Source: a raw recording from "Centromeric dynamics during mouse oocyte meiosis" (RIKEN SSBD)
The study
The collection holds confocal time-lapses of mouse oocytes in meiosis, on SUMO, PIAS ligases, Sgo2 and PP2A at centromeres, and on centromeric cohesion.

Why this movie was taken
It is one of several recordings of oocytes expressing mEGFP-tagged PIAS1, PIAS2 or PIAS4; the file name suggests a localization series for Fig. 1B. No drug or other treatment is stated. Left panel: fluorescence, a maximum projection of 17 planes 1.5 µm apart, so depth is lost and overlapping signals may lie at different heights. Green is mEGFP-PIAS1; magenta is not named for this set and is probably H2B-mCherry (chromosomes). Right panel: transmitted light, middle plane only. 0.128 µm per pixel, field 33 µm. 216 frames, about 2.99 min apart, 0 to 643.7 min; the meiotic stage at time 0 is not recorded. 113 frames are missing and black, leaving about 103 usable. Whole-field jumps are probably the microscope re-centring on the chromosomes. Images are smoothed, gamma 0.8, with one fixed contrast per channel, so a weak channel may show mostly background; bleaching is uncorrected. It is raw data, not chosen for what it shows, and may be uneventful.

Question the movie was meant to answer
Where is mEGFP-PIAS1 in the oocyte relative to the magenta signal, and does this change over the recording?

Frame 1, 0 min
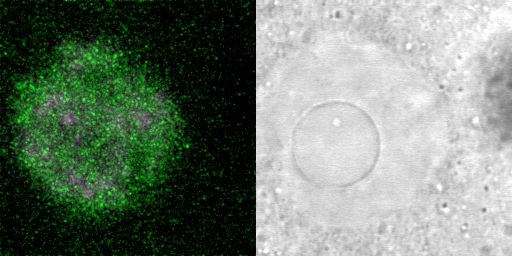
This is a fully grown mouse oocyte still in prophase I arrest: its germinal vesicle is intact, a clear, granule-free nucleus about 22 µm wide in transmitted light, holding one smooth nucleolus about 11 µm across with a small vacuole-like spot inside. In other work, high cAMP and PKA activity keep CDK1 low in such oocytes. Release from that brake activates CDK1, the envelope breaks down, bivalents condense and a spindle assembles. About 8–11 hours later, separase cleaves arm cohesin while Sgo2–PP2A protects centromeric cohesin.

PIAS1 is a SUMO E3 ligase that helps Ubc9 transfer SUMO to substrates, many of them chromatin proteins. The experiment asks where it resides as the nucleus gives way to condensed chromosomes, and whether it gathers at centromeres.

For now mEGFP-PIAS1 is nuclear: its dim, grainy signal fills the area of the germinal vesicle and drops to background in the cytoplasm, consistent with nuclear import behind an intact envelope. Most of the grain is probably detector noise, so single specks cannot be called PIAS1 foci. The second marker, probably H2B, forms faint, scattered patches, as expected of uncondensed chromatin, and PIAS1 shows no clear enrichment on them. The projection would mask any exclusion from the nucleolus.

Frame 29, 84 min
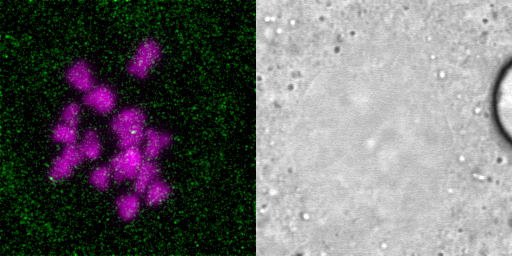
The oocyte has resumed meiosis and passed through germinal vesicle breakdown, presumably because CDK1 became active. mEGFP-PIAS1 left the nucleus in two steps. Over the first 33 min its nuclear signal faded by about a third while the envelope looked intact; another oocyte of this series, which condensed its chromosomes only about nine hours later, faded slowly in the same way, so bleaching or slow loss may explain this part. Between 33 and 42 min it then dropped by more than half, although the nucleolus and the outline of the clear nuclear area were still visible. Probably the envelope had become leaky before the nucleus lost its shape. Spreading from a 22 µm nucleus through a whole oocyte, typically 70–80 µm wide, would dilute the protein several tens-fold, enough to hide it; degradation or export could also contribute.

PIAS1 did not leave evenly. At 33 min, as the chromatin drew into lobes, the signal over chromatin was about twice that in the chromatin-free part of the nucleus, and a weak remnant still lay over the chromatin at 42 min. By 54 min none was left above background. Some PIAS1 was therefore probably held on chromatin until condensation.

Chromatin at 42 min was condensing into strands, many around the nucleolus. By 54–57 min the nucleolus had shrunk to a small remnant and thick chromosome masses had formed; by 84 min these have largely resolved into compact bivalents, confirming the second marker as chromosomal.

PIAS1 does not visibly coat the bivalents. Two bright specks lie on or at the tip of bivalents, but the other bivalents lack them, so centromeric enrichment remains unproven.

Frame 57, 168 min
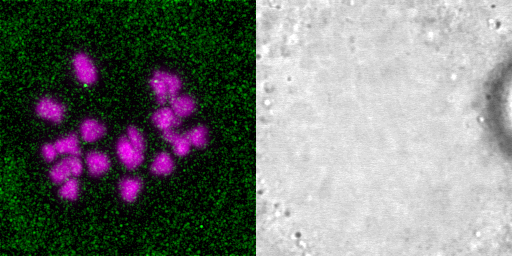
The oocyte is now in early prometaphase I, probably about two hours after breakdown. Its bivalents have become rounder and more compact, consistent with continued condensin-driven compaction. They have also spread from a narrow, crowded cluster into a broader, open arrangement, with much of the separation done by 126 min. In other mouse oocytes, microtubules growing from many organizing centres move bivalents outward into a belt around the forming spindle. That probably explains this spreading, but neither microtubules nor kinetochores are labelled. The last nucleolar remnant and nuclear outline have faded, leaving a granule-free zone around the chromosomes.

mEGFP-PIAS1 still does not coat the bivalents: its signal over them is about the same as right beside them. Its bright specks change position between frames, sometimes lying between chromosomes, and are no commoner on bivalents than around them, so the two at 84 min now look like noise or transient bodies rather than stable centromeric foci. The diffuse signal in the surrounding cytoplasm has meanwhile nearly doubled since 84 min, while the chromosome marker has changed little. A change of imaging depth therefore explains it poorly; continued synthesis of the fusion, or rising autofluorescence, would fit. The signal stays lower in the granule-free zone, where the spindle is presumably forming.

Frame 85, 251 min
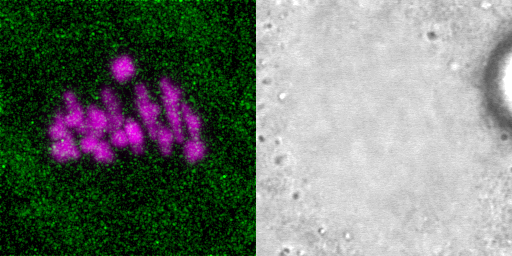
The oocyte is gathering its bivalents toward a spindle equator, so prometaphase I is well advanced. The scattered group, about 19 µm deep at 168 min, has become a band roughly 20 µm wide and 10 µm deep, with most of the narrowing complete by 225 min. Many bivalents then lengthen and line up nearly parallel across the band. This suggests that opposing kinetochore pulls are stretching them along the spindle axis, while chiasmata and arm cohesion hold the homologs together. Some of the longest profiles may be two bivalents overlapping in projection.

One bivalent, at the edge of the band at 237 min, now lies clear of it on one side and looks round. It probably lacks stable attachment to both poles, although an end-on view could also look round. Alignment is therefore incomplete.

mEGFP-PIAS1 does not gather at bivalent tips as they stretch: a few specks overlie chromosomes, but none form consistent pairs. Its faint signal remains weaker in the granule-free zone, probably the spindle region, than in surrounding cytoplasm.

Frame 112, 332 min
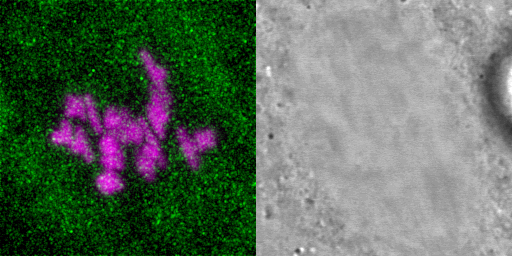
The oocyte has not held its tidy equatorial band: alignment has partly come undone, so it is still in prometaphase I. The outlying round bivalent returned to the band's edge by 263 min, but by 281 min other bivalents were shifting along the stretch axis in both directions. The group is now about 19 µm deep and 21 µm wide, with gaps between clusters. Most bivalents stayed roughly parallel until 317 min, which suggests that the spindle axis persisted while individual attachments changed. In other mouse oocytes, Aurora B/C stay close to the attachment sites even when bivalents are stretched, so attachments remain unstable [PMC7363986], and that probably explains this loosening. Spindle tilt could also spread the band in projection.

One profile now stretches about 12 µm toward one presumed pole. It probably includes the round bivalent, which lay beside a stretched one at 317 min, so this need not be homolog separation.

mEGFP-PIAS1 still shows no stable foci at bivalent tips, and it is now weaker over the bivalents than in the cytoplasm a few micrometres away. That cytoplasmic signal has kept climbing, by about half again since 251 min near the chromosomes, while the chromosome marker stayed level. A change in imaging depth alone is therefore unlikely; continued synthesis or growing autofluorescence remains possible.

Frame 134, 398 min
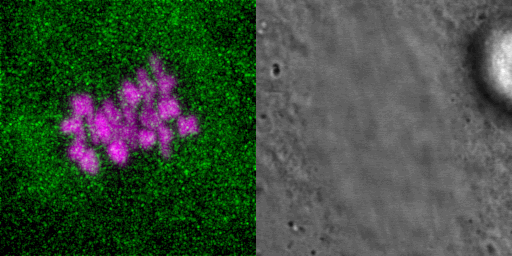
The oocyte has regathered its bivalents, so the loosening at 332 min was reversible and the cell remains in prometaphase I. Through 365 min the group stayed open, with a round bivalent just outside it on one side; by 374 min that bivalent had rejoined. By 398 min most gaps had closed, leaving a slanted band about 18 µm wide, and no bivalent now lies clear of the group. The band runs roughly across the long axes of the stretched bivalents. Faint parallel streaks in the clear zone share that axis, so they are probably spindle fibres. Renewed attachment and sliding along microtubules probably drive this recovery.

The long profile shortened from about 12 to 8 µm by 365 min, which favours overlapping bivalents over homolog separation. Several bivalents instead show two lobes joined by a thinner bridge, as expected of homologs pulled apart but still linked by chiasmata.

mEGFP-PIAS1 still forms no consistent foci at these tips. Its signal remains stronger in the flanking cytoplasm than in the presumed spindle region or over the bivalents. A jump in brightness around 356–368 min affected the chromosome marker as well, so it reports imaging rather than PIAS1.

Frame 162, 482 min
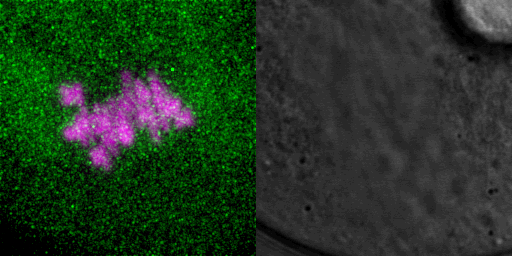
The oocyte is still holding its homologs together about seven hours after breakdown, in late prometaphase I, and its chromosomes have probably moved toward the cortex. The bivalents stayed in an open band through 464 min, then packed into a tighter slanted band by 476–482 min. One round bivalent now sits off its poleward side and another projects from the opposite side, so alignment is still incomplete. Whether that delays anaphase is debated for mouse oocytes: one study finds that a single bivalent can keep the checkpoint active [PMC3220673], while another notes that misaligned bivalents do not disturb the first division [PMC3898714].

The cell edge has come into view about 18 µm from the band, while the large droplet, probably oil left by microinjection, has receded by 4–5 µm. In other mouse oocytes, actin and myosin move the spindle outward at this stage. Rolling of the cell or drift of the droplet could contribute.

mEGFP-PIAS1 fades beyond the cell edge, so the diffuse signal is truly cellular, although autofluorescence remains possible. Its relation to the bivalents has shifted: at 398 min they were about a tenth dimmer than their immediate surroundings, and from 440 min they draw level and then become about a tenth brighter, while the chromosome marker is unchanged. This may be the first weak binding of PIAS1 to the chromosomes. The bright flanking cytoplasm overlaps the ends of the band in projection, however, and no paired foci mark the bivalent tips.

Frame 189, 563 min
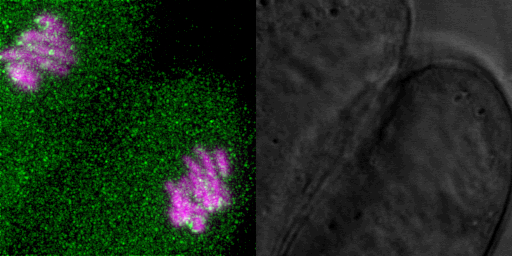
The oocyte has divided its homologs in anaphase I and is now extruding what is probably the first polar body, and mEGFP-PIAS1 has come onto the separating chromosomes. Before anaphase the plate turned by about 50° between 491 and 527 min, so the presumed spindle axis came to lie nearly parallel to the visible cell edge. One round bivalent was still off the plate at 527 min, so alignment was never seen to be complete. By 533 min, about eight hours after breakdown, the plate was splitting, presumably because APC/C destroyed securin and cyclin B, freeing separase to cleave arm cohesin.

The frame labelled 536 min shows the sets about 14 µm apart and the cortex bulging beside one of them. So large a step suggests that the recording skipped some time here. The sets then moved apart at roughly 0.5–0.6 µm per minute, to about 28 µm at 563 min, where a deep cleft separates two lobes, probably through spindle elongation and actomyosin furrowing. In other mouse oocytes, falling CDK1 activity drives an actin-powered push of the anaphase spindle into the cortex that makes it protrude [PMC6168559]. Abscission is not shown.

PIAS1 foci appear on both sets from about 539–545 min and persist in every usable frame to 563 min, several times denser on chromosomes than around them. Signal over the chromosomes is now about 1.5–1.7 times that beside them, against about 1.2 at 509–536 min. At 539–545 min many foci lay on the poleward side, where leading centromeres should be, but centromeres are unmarked. In a second PIAS1 oocyte the same gain began shortly before anaphase and strengthened through it. An oocyte that held its plate to the end of its recording showed no comparable gain, so the change follows anaphase rather than elapsed time. Falling CDK1 activity might permit the binding.

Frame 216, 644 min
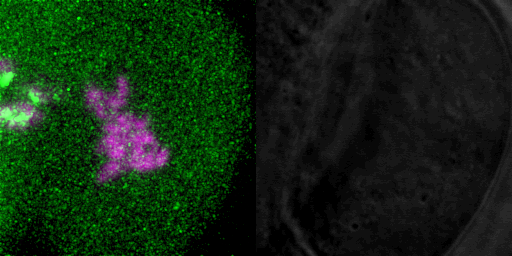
The oocyte has passed from anaphase I into the meiosis I–II transition. Its chromosomes stay condensed, as expected when there is no interphase, and the two sets now part ways in their PIAS1. The microscope followed the set in the rounded lobe, probably the first polar body, though a large one at 25 µm or more across. Its chromosomes formed a ring-like rosette about 10–11 µm wide at 572–599 min, then loosened from 611 min into an irregular 13–14 µm group with projecting arms, perhaps as the anaphase spindle's pull was lost. The other set came back into view at the field edge from 620 min, about 13–15 µm away, probably because the spindle came apart or the lobes turned.

mEGFP-PIAS1 foci stayed on the followed set in frame after frame through 620 min. They were at their clearest at 590–611 min, when roughly 15 bright spots lay on the chromosomes, many along the rim, and the signal over the chromosomes was about 1.6 times that around them. They had faded by 629 min and were gone at 638–644 min. This was lasting recruitment followed by loss, not flicker. The spots could be centromeric, but centromeres are unmarked.

The other set carries far more PIAS1: intense patches at 620 min, again at 638 min and broadly at 644 min, at about twice the surrounding signal. It is probably the egg's set. In another oocyte of this series, where the small polar body was clear, PIAS1 faded from the polar-body chromosomes while sharp foci on the egg's chromosomes kept brightening until the end. The egg therefore probably retains and strengthens the binding while the polar body loses it. Aggregation cannot be excluded, because only part of this set is seen. SUMO gathers around oocyte chromosomes after meiotic resumption [PMC9194678], so PIAS1 might modify centromere or cohesion proteins there before meiosis II, but no SUMO or cohesin is shown.

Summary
The oocyte began in prophase I arrest, with mEGFP-PIAS1 inside an intact germinal vesicle. Meiosis then resumed, presumably through CDK1 activation. PIAS1 faded slowly to 33 min and dropped steeply by 42 min, while the nuclear outline was still visible and the last remnant lay over chromatin; the chromatin condensed into bivalents by 84 min. The bivalents spread by 168 min and gathered into an equatorial band by 251 min, stretching along one axis as expected of opposing spindle pulls resisted by chiasmata and arm cohesion. The band loosened by 332 min, regathered by 398 min and tightened by 476–482 min, probably as kinetochore attachments were corrected. The plate turned by about 50° between 491 and 527 min, and homologs began to separate by 533 min, presumably once separase cleaved arm cohesin. PIAS1 foci appeared on both sets by 539–545 min. By 563 min a deep cleft divided two lobes, probably the oocyte and its first polar body. The followed set formed a rosette at 572–599 min, then loosened without decondensing and lost its PIAS1 foci by 638 min, while the other set carried intense PIAS1 from 620 min to the end.

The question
The movie answers much of it: mEGFP-PIAS1 changes place at two moments. It starts nuclear, without clear enrichment on chromatin at 0 min, and leaves at breakdown. From 54 to about 425 min it is diffuse and no stronger over the bivalents than beside them, while its cytoplasmic signal rises several-fold. From 440 min the signal over the bivalents slowly overtakes that beside them, which may be early binding or overlap with bright cytoplasm. From about 545 min it is clearly on the chromosomes, as many persistent foci at about 1.5–1.7 times the surrounding signal, on both sets. It then fades from the followed set, probably the polar body's, and is strongest on the other, probably the egg's. A second PIAS1 oocyte shows the same sequence with sharper foci, and one that kept its plate shows no comparable gain. Centromeric localization is suggested by the discrete foci, many on poleward edges early in anaphase, but is not established: centromeres are unlabelled and projection can create false overlap.

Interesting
1. PIAS1 left the nuclear area before its outline disappeared, and the last of it lay over chromatin. The envelope may become permeable before it disassembles, freeing soluble PIAS1 first and a chromatin-bound pool later; export, degradation or bleaching could contribute. The order is fairly certain, the cause is not. Test it with an inert nuclear reporter, a lamin marker, and export or proteasome inhibitors.

2. PIAS1 joined the chromosomes around anaphase I, as persistent foci on both sets. Falling CDK1 activity could permit the binding, but in the second oocyte it persists to the end of the recording, long after anaphase, so low CDK1 may not be needed to keep it. The recruitment is clear; its site and cause are not. Test it with a centromere marker, acute CDK1 inhibition in metaphase I, ligase-dead PIAS1, and staining for endogenous PIAS1 and SUMO.

3. PIAS1 faded from one set while it became intense on the other. The egg may maintain the binding and the polar body lose it, a reading supported by the second oocyte; aggregation on the partly visible set is less likely but open. I am moderately confident. Test it with longer imaging of both sets, membrane and viability markers, and mEGFP alone.

4. A round bivalent still lay off the plate at 527 min, just before anaphase. This could reflect delayed attachment correction or a checkpoint that tolerates one misaligned bivalent, which is debated [PMC3220673, PMC3898714]. Tilt affects the projection and frames are missing. Test it with kinetochore and Mad2 markers, Aurora B/C inhibition and chromosome counts in the egg.

